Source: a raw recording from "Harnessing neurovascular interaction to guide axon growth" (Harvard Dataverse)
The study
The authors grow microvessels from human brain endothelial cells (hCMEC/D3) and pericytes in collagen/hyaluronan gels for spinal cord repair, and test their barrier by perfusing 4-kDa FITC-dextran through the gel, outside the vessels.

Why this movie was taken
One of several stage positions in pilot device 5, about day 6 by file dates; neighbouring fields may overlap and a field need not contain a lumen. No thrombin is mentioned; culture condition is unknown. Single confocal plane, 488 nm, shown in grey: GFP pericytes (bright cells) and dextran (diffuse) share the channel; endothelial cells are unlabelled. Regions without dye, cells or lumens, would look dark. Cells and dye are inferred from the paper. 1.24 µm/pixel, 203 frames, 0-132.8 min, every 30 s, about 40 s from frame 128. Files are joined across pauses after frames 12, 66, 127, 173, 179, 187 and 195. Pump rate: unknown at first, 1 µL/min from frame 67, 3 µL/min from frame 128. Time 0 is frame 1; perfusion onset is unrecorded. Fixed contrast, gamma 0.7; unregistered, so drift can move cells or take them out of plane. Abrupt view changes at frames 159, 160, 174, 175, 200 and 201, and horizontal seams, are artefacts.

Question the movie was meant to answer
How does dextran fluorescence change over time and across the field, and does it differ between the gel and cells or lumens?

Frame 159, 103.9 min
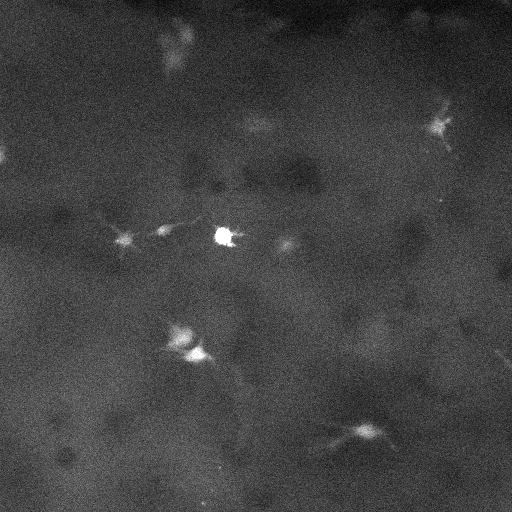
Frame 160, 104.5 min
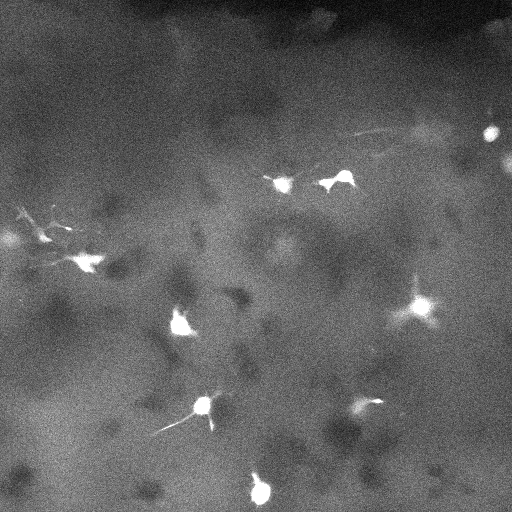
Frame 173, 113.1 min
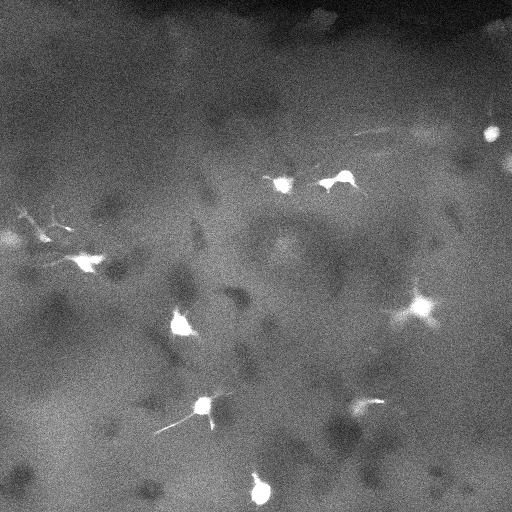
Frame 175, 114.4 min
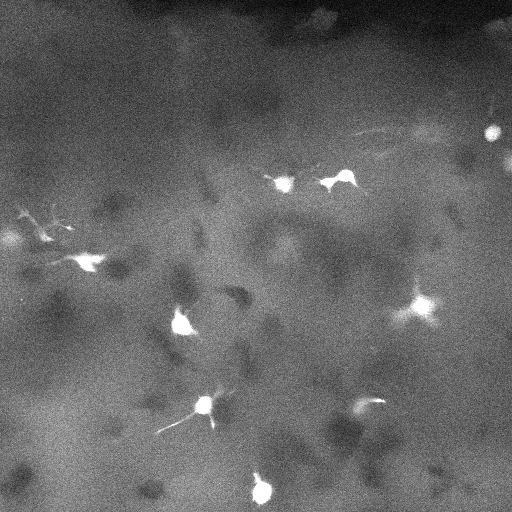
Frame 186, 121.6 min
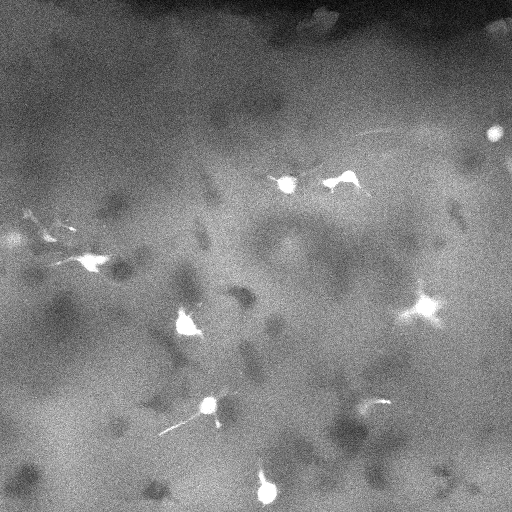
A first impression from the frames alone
A dye-poor structure beside the left central pericyte recurs at the same place in three focal planes. Frames: the excursion at frame 159 shows its largest dye-poor cluster at almost the same lateral place where frame 174 shows a dark patch against the left central pericyte. From about frame 195 a small dark patch also emerges there in the usual plane. The notes treat these sightings separately. Inference: one dextran-excluding object may extend through depth next to a GFP pericyte. It could be an endothelial cluster, a cord or a small vessel running obliquely or along the optical axis, which would make it the best place in this field to look for a lumen. Stacked separate cells, or shading by cells lying between the plane and the objective, are real alternatives, and no wall is resolved.

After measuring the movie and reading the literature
A dye-free patch recurs at three depths
A patch of gel that the dye does not enter sits beside one glowing support cell in three focal planes, most likely because a clump of unlabelled cells extends through depth there, but the same overlap is found at 4 of the 10 glowing cells counted and no vessel channel can be seen.

Unlabelled cells show as dark holes when dye fills the gel, so a hole at the same place in several focal planes could have depth. What is untested comes first: with no z-stack, endothelial marker or known z step, continuity, identity and a lumen cannot be checked.

The observation holds at one site, in two single-frame excursions plus the usual plane. Frames 173, 174 and 159 register within about 3 px, and neither excursion is another stage position. At one threshold the hole covers 52 px in the late usual plane, 460 in frame 174 and 1417 in 159. The 174 hole lies wholly inside the 159 hole; a random position would do so with probability 0.003, though the site was picked after looking. One detail was wrong: the usual-plane patch does not start at frame 195 but deepens gradually, from a ratio of 0.95 in frames 41-66 to 0.83 in 196-203.

The best reading, inferred at about 45%, is a clump of dye-excluding cells, probably endothelial, lying mainly in the two excursion planes and reaching the usual plane. Optical blur of the 174 hole cannot make the 159 hole: it would need 2.4-fold gain. The weak link is the usual plane, where the patch is small, 12 px off and could be blur from 174 or a separate cell. Focus drift towards 174 is a possible cause of its emergence, but only 5 of 7 bright markers move that way.

The site is not special. Of 27 patches in 174, 70% recur in 159 against 9% by chance, and 3 of 3 other movies show above-chance recurrence between planes. Dark pixels common to all three planes lie beside 4 of 10 bright cells, and growth from 174 to 159 is seen in only 4 of 27 patches while 8 shrink. Thick optical sections may contribute everywhere. Shadowing by the pericytes is not supported, although this cell has the lowest ratio in 159 (0.87, null 0.91-1.18).

Neither averaging nor projection made the holes in 159 and 174, which are visible in the raw frames; gamma makes the ratios display values.

The nearest paper is the source itself, which reports multicellular, dextran-excluding vessels with pericytes in this culture; dark-cell imaging with dextran, including a z-stack, is also known. What remains is a candidate spot for a z-stack, not evidence for a vessel.

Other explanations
Separate cells stacked or touching, including a separate small cell in the usual plane: about 30%. For: 12 px offset, tiny usual-plane patch, two lobes. Against: 2-3 px agreement of 174 and 159. A z-stack would decide.
Optical spread or shading making one object appear in several planes: about 15% as the main cause. For: recurrence is field-wide; a blurred 159 patch correlates 0.76 with the 174 patch and could supply part of it (gain 0.49), and blur of 174 correlates 0.56 with the usual plane at gain 0.25, so the faint usual-plane patch may be mostly blur from 174. Against: scaled blur of 159 gives about half of the peak seen in 174 (0.27 x 0.49 against 0.29), and blur of 174 cannot give 159.
Chance overlap or other: about 10% (0.003 for this cover at a random position, a check, but post hoc).
Shadow of the bright pericytes: not supported. At 10 bright cells the ratio in 159 is 0.87-1.34, 5-95% null 0.91-1.18; 4 of the 10 (0.87, 0.90, 0.88, 0.90), this cell lowest, fall just below it, so a small contribution is not excluded.
Different field or sideways jump: excluded.

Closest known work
PMC6379421 (opened) is nearest: same cells, gel and dye; dextran-excluding multicellular vessels with pericytes are the expected structure. Left as new: only a location in an unpublished pilot where a dark patch aligns in three planes.
PMC8341626 (passages opened): fluorescent dextran outside cells outlines unlabelled cells as dark objects, including in a z-stack. Same principle; mouse marrow and lymph node, two-photon.
PMC10902105 (passages opened): review of shadow imaging, including confocal with GFP cells; brain tissue.
PMC6551886 (passages opened): brain endothelial and pericyte co-culture with abluminal pericytes; moulded 150-um vessels.
PMC3877341 (abstract only): endothelial tubes recruiting pericytes in 3D fibrin.

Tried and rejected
Rejected: a large sideways shift of frame 159, and origin in another stage position; onset at frame 195 (gradual); frame 159 as a blurred copy of 174.
Against the finding being special: in the usual plane several other pericytes have dark neighbours (ring minimum 0.79-0.89, others 0.99-1.03); 4 of 10 have dark pixels common to all three planes.
Not informative: frame 200 strip. Not calculated: z distance (objective and pinhole unknown).
Processing: patches were seen in unaveraged frames 159 and 174, so averaging did not make them; the usual-plane values use averages of registered frames but single frames agree. There is no projection. The ratio uses a local background, so areas near bright cells depend on masking; gamma 0.7 means ratios are display values, not concentrations.

